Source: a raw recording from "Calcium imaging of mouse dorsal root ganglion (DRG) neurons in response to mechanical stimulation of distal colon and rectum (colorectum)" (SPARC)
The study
The authors remove mouse colorectum with its spinal nerves and attached ganglia (T12 to S1), keep them alive in warm Krebs solution, and image ganglion neurons while stimulating the colorectum mechanically and chemically.

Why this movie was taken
It is one raw recording of many, collected to map which neurons at which spinal levels respond; it was not chosen for what it shows. L1 ganglion, zymosan-group mouse (sex not given). VGLUT2 sensory neurons express GCaMP6f (brighter when calcium rises); widefield. The file name suggests graded distension (15 to 60 mmHg), but this is not certain; onset times are unrecorded. Left: fluorescence, reduced in size. Right: same field, aligned, each spot's rise over its baseline relative to its surroundings (black none, white 6%), lightly smoothed in space and time. The right panel hides field-wide changes; focus shifts, movement or debris can light it up, and rings or crescents are probably dust. One frame in 7 of 1225 is kept (175), so brief events may be missed. No time stamps; complete recordings in the series last about 30 to 35 s. Scale unknown.

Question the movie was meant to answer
Do any neurons in this ganglion change their calcium signal during the recording, and if so where, when and for how long?

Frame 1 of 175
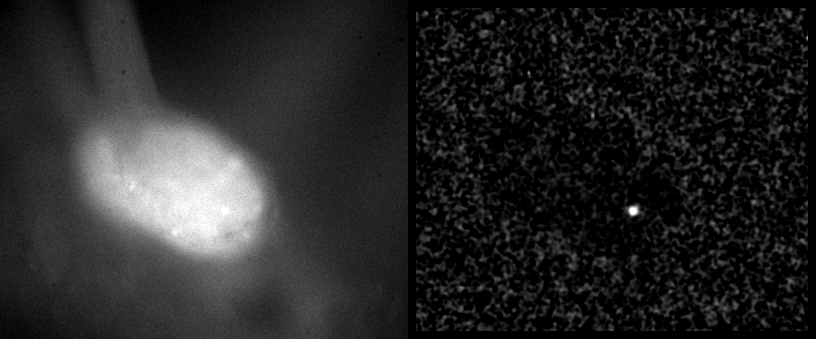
The L1 dorsal root ganglion holds the cell bodies of sensory neurons, each of which sends one axon branch to the periphery and another to the spinal cord. Here it is a bright oval packed with GCaMP6f-expressing VGLUT2 neurons, with a dimmer nerve or root joining one end. A minority of L1 neurons are known to supply the colorectum, through the lumbar splanchnic pathway. Stretch of the gut wall opens mechanosensitive channels in their endings. The resulting spikes travel to the ganglion and can invade the soma, where voltage-gated channels admit calcium and GCaMP6f brightens. The recording asks which somata respond, probably to graded distension, in a mouse from the group given zymosan, which is used to sensitise colorectal afferents.

One neuron already has raised calcium: a compact, soma-like spot toward the end of the ganglion away from the nerve stands well above its baseline and coincides with a bright cell in the fluorescence. It may be firing spontaneously, answering a stimulus already under way, or still clearing calcium from earlier spikes; one frame cannot separate these. Other bright somata show no comparable rise, so their brightness probably reflects indicator level or resting calcium. The faint speckle, stronger outside the ganglion where light is scarce, is noise.

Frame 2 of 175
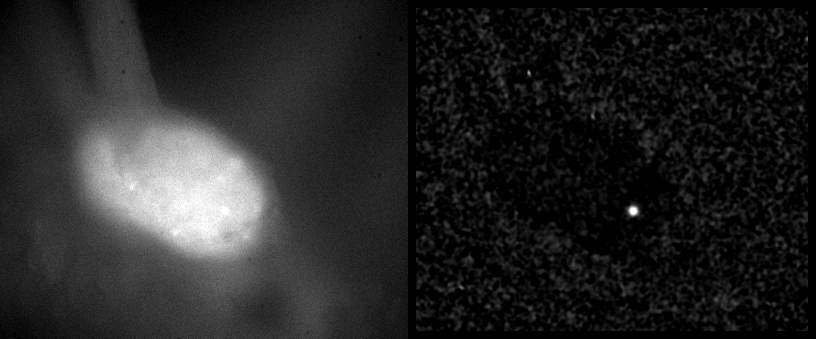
The same single neuron still has raised calcium, and no other soma in the ganglion has joined it. Its spot is unchanged in place and size and remains at the top of the display range, so a modest rise or fall above 6% would not show.

If this recording runs about as long as the others in the series, only about 0.2 s separates the two frames. Somatic calcium and GCaMP6f typically take longer than that to recover after a burst of spikes, because pumps and exchangers must clear the calcium and the indicator must release it. Persistence therefore fits both continued firing and slow clearance from earlier spikes, and smoothing in time adds to the overlap. The steady position on a bright cell does make a chance noise peak unlikely. The silence of the neighbours argues against a ganglion-wide volley, though weak responses could be lost in the speckle.

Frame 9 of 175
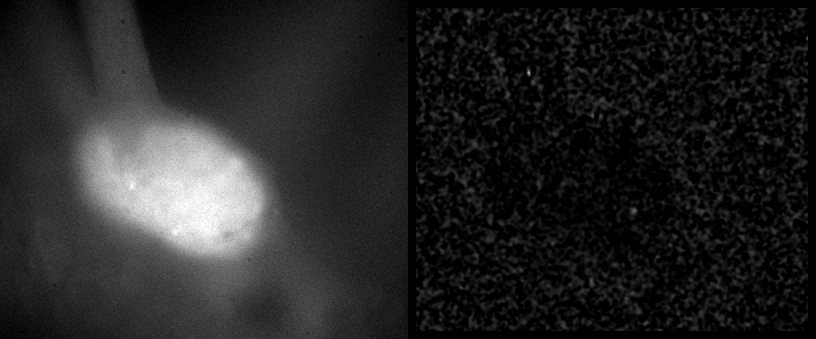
The active neuron is clearing its calcium, and its firing has probably stopped or fallen sharply. Its rise shrinks steadily from at least 6% to roughly 2%, still clearly above the noise, so the soma has shed most of its load but not all of it, and it now blends into its neighbours. The fall takes roughly 1 to 1.5 s, if this recording has the usual length. That pace suits a soma recovering after spikes: membrane pumps, exchangers and internal stores remove calcium while GCaMP6f releases it. The smooth decline, with no visible rebound, now favours clearance over the sustained firing left open earlier, although sparse single spikes could be missed.

Other bright somata stay bright and in place, so a focus shift or bleaching is an unlikely cause. No other neuron visibly responds. Since the rise began before the movie, its trigger and full duration stay unknown: spontaneous firing may have ended, or a distension response may have ended or adapted.

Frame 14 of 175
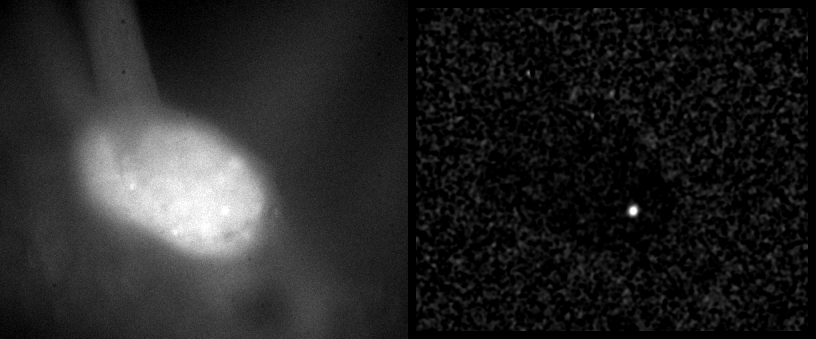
The same neuron is firing again, so the earlier fall was a pause rather than the end of its activity. Its calcium barely changes at first, then climbs from about 2% to at least 6% within about 0.6 s, assuming the usual recording length, and the soma again stands out from its neighbours. Temporal smoothing blurs the exact onset. This rise is quicker than the preceding decline, as expected when spikes open voltage-gated calcium channels rapidly and slower clearance follows. A short burst is more likely than one spike, but the spike count cannot be read from this signal, and the capped display prevents comparing the two peaks.

No other soma visibly responds, which argues against movement or a focus change. Two rises in one neuron could reflect intermittent spontaneous firing, perhaps linked to zymosan sensitisation, or renewed drive from the gut wall through a further pressure step or a local contraction. Without stimulus timing, these remain guesses.

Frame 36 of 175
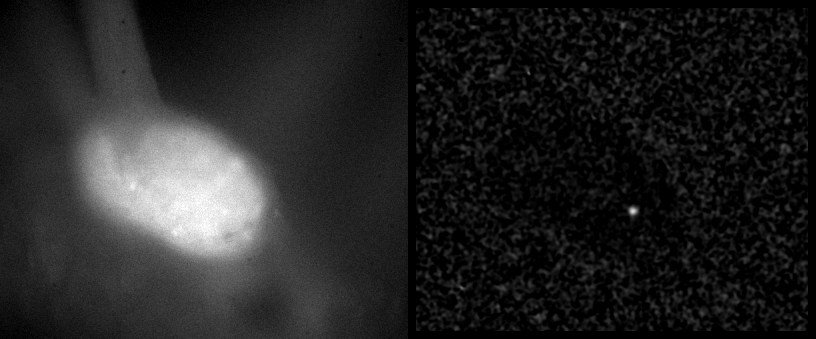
The same neuron has come through a longer bout of activity and is now clearing its calcium again. Its rise stays above 6% for nearly 4 s, at the usual recording length. The spot broadens steeply over the first second and slightly more until about 2.5 s, then shrinks and drops to an intermediate level, while the soma fades back toward its neighbours. Because the display is capped, the broadening is the best hint that calcium kept climbing after the initial jump, so spikes probably continued to arrive; "short burst" in the last note may understate this firing. A single very large influx decaying from a high peak would also hold the signal above the cap, but would not explain the broadening as well.

The fall suggests that firing has slowed or stopped and that extrusion and uptake now exceed entry. No other soma visibly responds. Activity that waxes and wanes in one cell fits either intermittent spontaneous discharge or fluctuating drive from the gut wall.

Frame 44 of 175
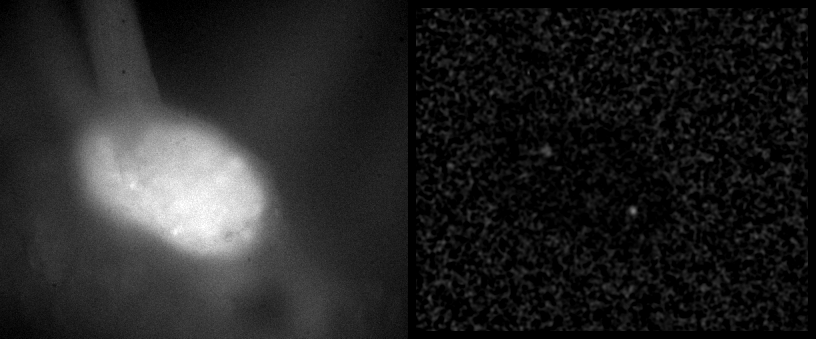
The active neuron clears this longer load slowly, and its calcium then stops falling a little under halfway up the display range. The same span of decline that took it about 0.7 s after the opening bout now takes about 1.5 s, at the usual recording length, and the fall flattens over the last half second. Its earlier pause bottomed out at a similar level, so what differs is the pace of clearance rather than the residue. A heavier calcium load would do this: in other dorsal root ganglion neurons, longer spike trains lengthen the decay of the GCaMP signal, and very long ones leave a plateau (PMC6709205). Sparse spikes continuing during the decline could look the same.

A second neuron may be starting to respond. In the latest frame a faint, soma-sized spot appears inside the ganglion, in the half nearer the nerve, where background speckle is low. It is absent until about a frame before, and the fluorescence there steps up by about 4%, so it is a good candidate, though it needs to persist. If real, it begins just as the first cell stops declining, which leaves open a trigger shared by both.

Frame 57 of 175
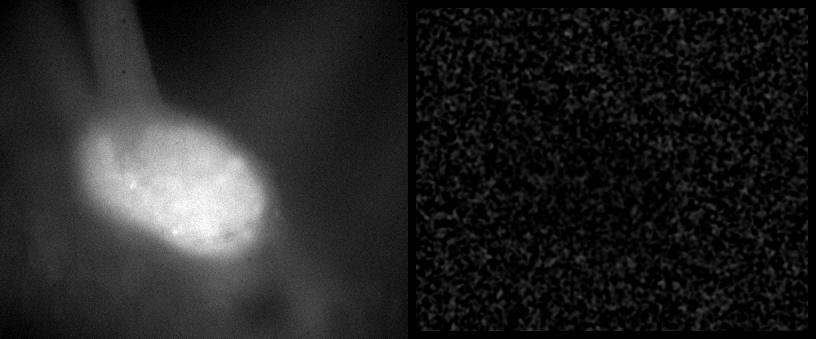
A second neuron is now a convincing responder. Its soma in the half nearer the nerve dips only partly after its first small rise, climbs to a larger peak at the same place, then fades into the noise within about a second, at the usual recording length. Its fluorescence briefly rises by about 7%, so this is a real but short calcium load, probably from a few spikes or a brief burst.

The first neuron fires again from its residual level. Its calcium climbs for about 0.8 s to the top of the display range, and the soma stands out in the fluorescence. It then declines over roughly 1.5 s to about 1%. This fall is about twice as fast as the one after the long bout and matches the one after the opening bout, which fits the idea that clearance slows with the size of the load, although a few continuing spikes could also have prolonged the earlier decline.

Both cells start to rise within a frame or two of each other and peak at almost the same moment, about 0.2 s apart at most. No other soma rises with them, so a shift or flicker of the whole field is not the cause. A shared gut-wall stimulus could recruit both, but one coincidence may be chance.

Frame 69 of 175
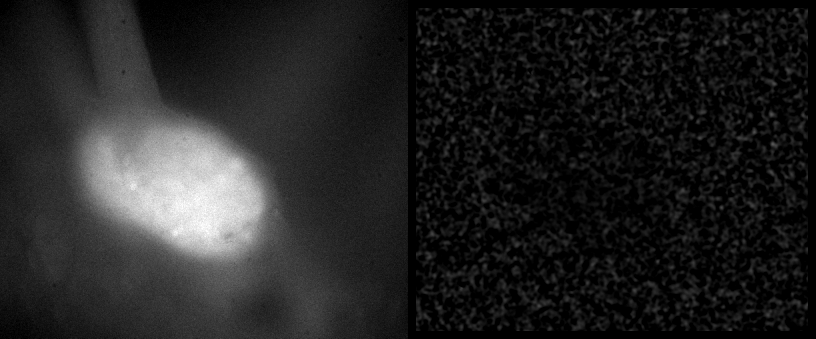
The first neuron finishes clearing its calcium, and the ganglion then falls quiet. A trace of about 1% lingers at its soma for roughly half a second to a second, then sinks into the speckle, leaving a little over 1 s without any detectable response, at the usual recording length. The weak responder nearer the nerve stays at baseline and no other soma joins in. This is the first neuron's clearest return to baseline; its earlier pauses ended while the soma still held about 2 to 3%. Calcium removal has evidently caught up with entry, so spiking has probably stopped or become too sparse to detect.

The short, small tail contrasts with the slow, drawn-out decline after the longer bout. A smaller calcium load, leaving less for mitochondria and other stores to return, would explain that, and so would fewer stray spikes. If the gut wall is still stretched, these cells are not holding a sustained discharge; a released stimulus, adaptation or a gap in spontaneous firing would all look like this.

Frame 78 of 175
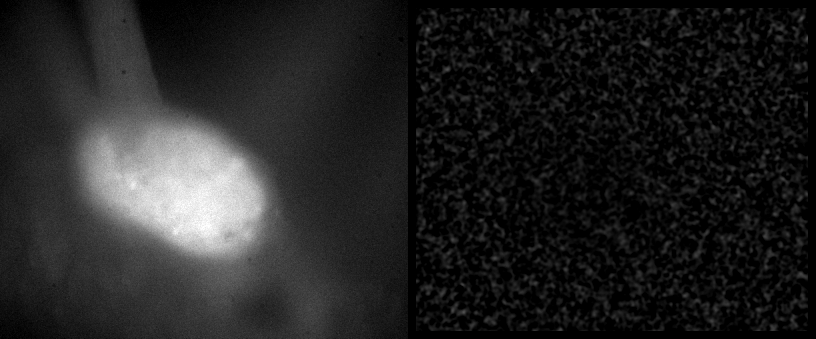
Both responding neurons stay quiet, and no other soma in the ganglion shows a detectable calcium rise. The silence has now lasted about 3 s, if this recording has the usual length, with nothing above the speckle at either cell's position or elsewhere in the ganglion.

The first neuron's earlier pause ended within about a second, so its activity is not evenly paced. It came as a cluster of bouts followed by a real lull. Irregular spontaneous discharge could do this, and so could a drop in drive from the gut wall or adaptation of the endings. The signal also shows no late rebound, so any calcium returning from mitochondria is too small to detect here. Single spikes that admit too little calcium to rise above the noise could still be occurring.

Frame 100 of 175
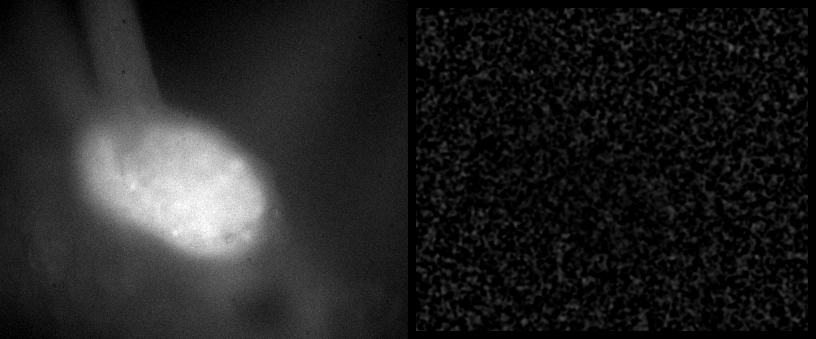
Both responding neurons stay at baseline, and no other soma shows a detectable calcium rise. The silence has now lasted about 7 s at the usual recording length, far longer than the roughly one-second pause between the first neuron's early bouts, and all detected activity falls in about the first third of the recording. A tiny point that flickers on the nerve sits on a fixed dark speck, so it is probably dust rather than axonal calcium.

Such a long lull makes steady ongoing discharge unlikely, although irregular spontaneous bursting remains possible. In earlier work on a similar preparation, graded distension used 5 s steps and low-threshold muscular afferents answered every pressure (PMC6513768). If this recording follows that scheme and pressure is still climbing, such afferents should fire again and higher-threshold ones should join. Neither happens here, so the stimulus may have ended or be on hold, or these cells may not be driven by distension. Adaptation is also plausible, since splanchnic muscular afferents adapt faster than pelvic ones (PMC6288476). The ganglion's somata keep their brightness and sharpness, so loss of focus does not explain the quiet.

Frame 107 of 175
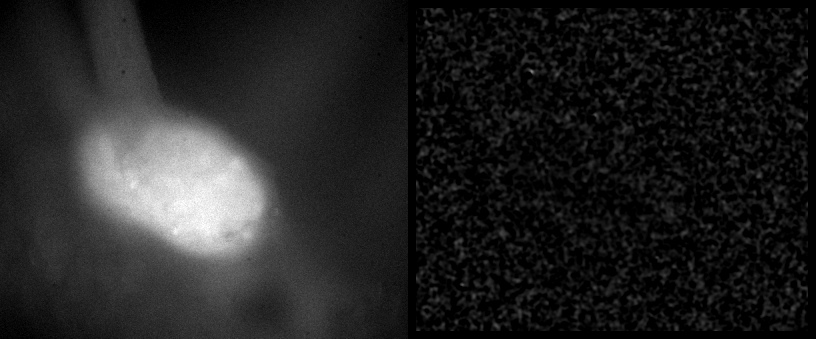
Both responding neurons remain at baseline and no other soma shows a detectable calcium rise, so the silence now reaches about 8 s at the usual recording length. Nothing at either cell's position stands above the speckle, and the ganglion's somata keep their brightness. Any spiking is therefore too sparse to load a soma with measurable calcium, and the gut wall is not visibly recruiting new afferents.

The small point on the nerve brightens into a short dash at the end, and a fainter one appears at the ganglion's upper margin. Both are much smaller than a soma and the first still sits on the dark speck, so neither is good evidence of axonal calcium. They more likely mean that the tissue has shifted slightly against fixed dust. A gut contraction or pressure change tugging on the nerve could cause such a shift, but so could bath flow, and no neuron has responded to it so far.

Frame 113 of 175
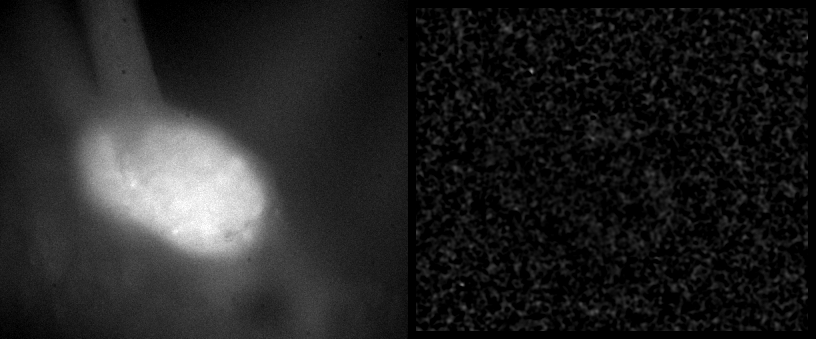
Neither responding neuron shows a renewed calcium rise and no other soma responds convincingly, so the silence now reaches a little over 9 s at the usual recording length. Whatever drove the early bouts has not come back strongly enough to load a soma with visible calcium.

At the ganglion's far margin, away from the nerve, a faint soma-sized patch lingers for roughly a second, then fades. A few spikes in a cell at that edge could produce it, but it barely exceeds the speckle and no soma visibly brightens there. Diffuse lightening along the margin afterwards makes a slight shift of the ganglion's bright edge the likelier cause.

The brief dash at the upper margin lies on a fixed dark speck, like the point on the nerve, which supports tissue moving against dust. If gut contraction caused that shift, it did not visibly excite these afferents; bath flow would fit equally well.

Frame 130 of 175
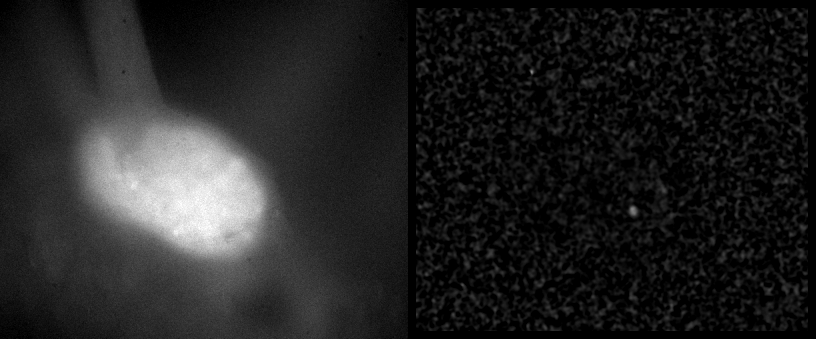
The first responder is loading calcium again, ending about 11 s of detectable silence at the usual recording length. The new signal is centred on the same soma, to well within a cell's width, so this is almost certainly that neuron resuming fire rather than a neighbour. A faint soma-sized spot appears and brightens over about a second to roughly half the display range. The cell's earlier jump was faster and larger, so this build-up suggests spikes arriving at a modest rate, adding calcium slightly faster than it is cleared.

The dust signals at the upper margin also brighten for part of this time, so the tissue is still creeping, but they fade when the field slips back at the end while the soma keeps its rise. That argues against tissue movement as the cause. The second neuron stays quiet, so there is no sign of shared recruitment this time. The long lull was evidently a pause rather than the end of this neuron's activity. Irregular spontaneous discharge or a renewed gut-wall stimulus could explain the return.

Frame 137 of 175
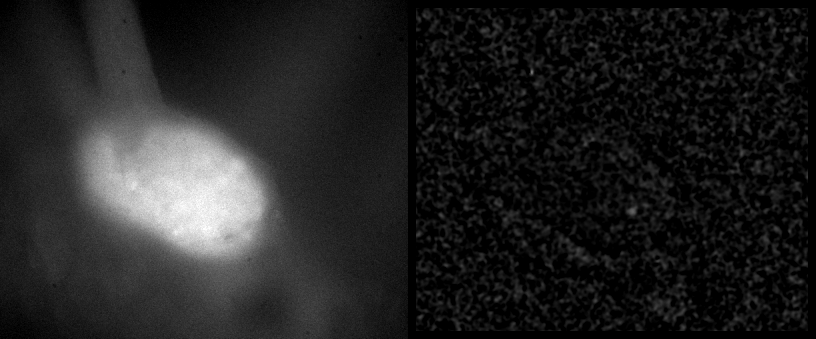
The reactivated first responder reaches the top of this bout and then begins to clear its calcium. Its rise grows a little further, holds for roughly half a second at about three-quarters of the display range, then drops to about half that level within about 0.4 s, at the usual recording length. Spikes probably kept calcium entry balanced against removal during the hold, then stopped or thinned out. This bout is weaker than the earlier one that stayed above 6% for nearly 4 s, so fewer spikes or a lower firing rate are likely.

The ganglion's lower margin lightens faintly as the soma dims, which suggests a slight shift, but other bright somata keep their brightness, so the fall is a real change in this neuron. No second soma responds. A lone, modest bout after a long silence fits irregular spontaneous discharge somewhat better than a strong distension step, which would be expected to recruit more afferents; a weak local gut contraction remains possible.

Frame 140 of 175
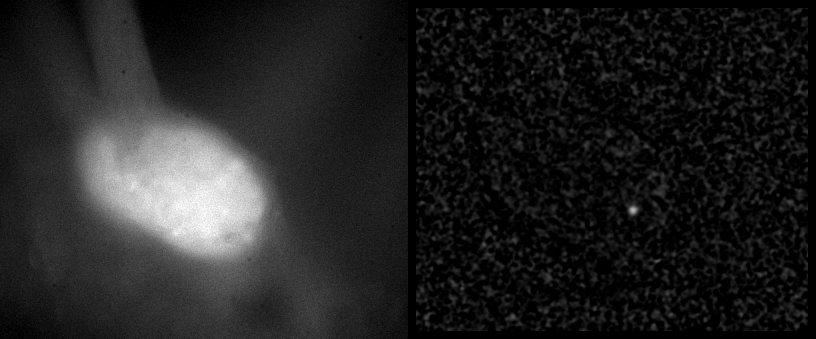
The reactivated neuron takes on calcium again before it has fully cleared the last load, so its return is a cluster of bouts rather than a single one. Its rise bottoms out at a little over 2%, then nearly doubles within about 0.4 s, at the usual recording length, to a compact soma-sized spot well up the display range and apparently still below 6%. New spikes probably reopened voltage-gated channels and tipped entry past removal; this climb is faster than the second-long build-up that opened the bout, suggesting spikes arriving closer together.

The lightening along the ganglion's lower margin fades as the soma recovers, but other somata neither dip nor recover with it, so the pause belongs to this neuron. Because calcium never reached baseline, the pause in firing may have been brief or only partial. No second soma responds. Closely spaced bouts after a long silence echo this cell's early pattern, fitting intermittent discharge, though fluctuating local drive from the gut wall remains possible.

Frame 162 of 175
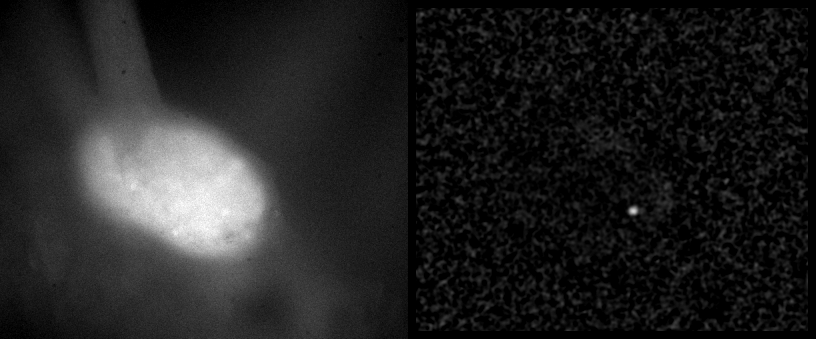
The reactivated neuron keeps firing in a string of closely spaced bouts. Its calcium climbs to the 6% cap within about 0.7 s, falls by nearly half, returns to the cap, dips again more shallowly, peaks a third time, then starts to fall, all over about 4 s at the usual recording length. The peaks come roughly 1.3 to 1.5 s apart, and calcium never nears baseline between them. Since this soma cleared most of its opening load in 1 to 1.5 s, new spikes must have arrived before each recovery was complete, so the firing is grouped rather than steady. The final decline suggests another gap in firing, with the rise still well above the noise.

These bouts are stronger than the modest one that opened the cluster, so my argument there against a distension step loses some weight. However, no second soma joins, and the faint haze elsewhere in the ganglion is too diffuse to be one cell. A burst-generating rhythm in the neuron itself would give such spacing, as would pulsing drive from gut contractions or flow to this single afferent; the movie cannot separate these.

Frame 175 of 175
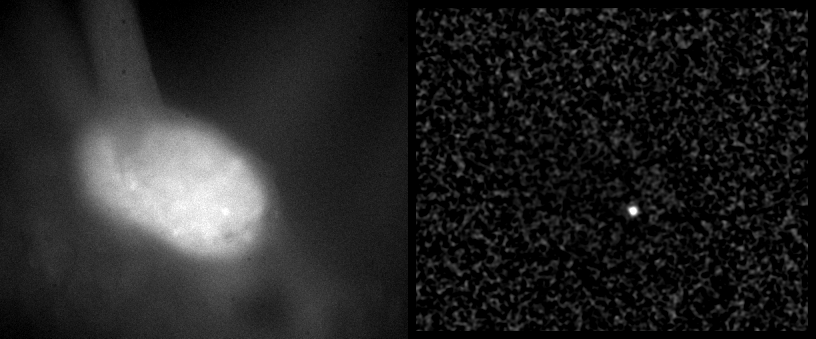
The reactivated neuron, matching the first responder in position, pauses and then fires strongly again, so the recording ends with it mid-bout. Its rise falls to about 2.5% over about 0.7 s, at the usual recording length, as removal outpaces entry. It then climbs to at least 6% within about 0.6 s and stays there to the last frame, while the spot keeps broadening and the soma again stands out from its neighbours. The broad, capped spot suggests a heavier spike load than in the preceding peaks. Stronger speckle at the very end probably reflects less smoothing.

No second soma joins. Overall, one neuron fires in irregular bouts during the first third, falls silent for about 11 s, then fires in repeated bouts for the last 9 to 10 s; another, nearer the nerve, gives two brief, smaller rises early on. Such sparse, uneven activity fits intermittent spontaneous discharge or fluctuating gut-wall drive to one afferent. Without stimulus timing, neither distension sensitivity nor a zymosan effect can be established.

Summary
Sensory neurons of the L1 ganglion carry signals from the body to the spinal cord. When spikes invade a soma, voltage-gated channels admit calcium and GCaMP6f brightens; pumps, exchangers and stores then remove it. Times assume about 32 s in total. One neuron, in the half away from the nerve, already has raised calcium at the start. It clears about two-thirds of this by about 1.5 s, then jumps to at least 6% and stays there for nearly 4 s. It declines slowly to a residue of 2 to 3% by about 8 s, fires once more, peaking near 9 s, and returns to baseline by about 11 s. A silence of about 11 s follows. From about 22.5 s the same soma loads calcium in repeated bouts, several of them 1.3 to 1.5 s apart, and is still at the display cap at the end. Its centre matches the early one to well within a cell's width, so it is almost certainly the same cell. A second neuron, nearer the nerve, shows two brief rises between about 8 and 9.5 s. The other somata show no convincing response.

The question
Yes: two neurons change their calcium, one at length and one briefly. The first, in the half away from the nerve, is active from frame 1 to about frame 61, undetectable from about 62 to 122, and active again from 123 to 175. Its first onset and last offset fall outside the recording. The second, nearer the nerve, responds between frames 44 and about 53. In a companion recording of the same ganglion in another layer, a soma at the second neuron's position gives four similar brief rises, which supports its being a real cell. The movie therefore answers where and when clearly for these cells and partly for the ganglion, since weak, brief or out-of-focus responses may be missed. It does not show what caused the activity, because stimulus times are unknown.

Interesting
1. One neuron fires in clusters of bouts separated by a long silence. The pattern is clear; its cause is not. It could follow pressure steps or gut contractions, or be ectopic or intrinsic bursting, perhaps because dissection cut axons of neurons that supply other tissues. Synchronised pressure recording, colorectal retrograde tracing and local anaesthetic on the nerve beyond the ganglion, which has silenced peripherally generated spontaneous activity in another ganglion (PMC11017743), would separate these.

2. Calcium clears about half as fast after the longest early bout (about 1.5 s for a span that takes 0.7 to 0.8 s after the bouts before and after it). Slower clearance of a larger load is a good candidate, since longer spike trains lengthen GCaMP decay in other ganglion neurons (PMC6709205); sparse continuing spikes are the main alternative. Confidence is moderate that the slowing is real and low about its cause. Simultaneous electrical recording, or evoked trains of set length with SERCA or mitochondrial uptake blocked, would test this.

3. The second neuron and the first cell's third bout start and peak within about 0.2 to 0.4 s of each other, but the second stays quiet during the first cell's other bouts. In the companion recording the soma at its position rises without a detectable change at the first cell's position, although that cell may be out of focus there. A shared stimulus, coupling through satellite glia (reported to increase after colonic inflammation, PMC4602093) or chance could explain the single coincidence; any coupling cannot be obligatory. Confidence is low. Repeated trials, gap-junction blockers and comparison with saline-treated mice would help.

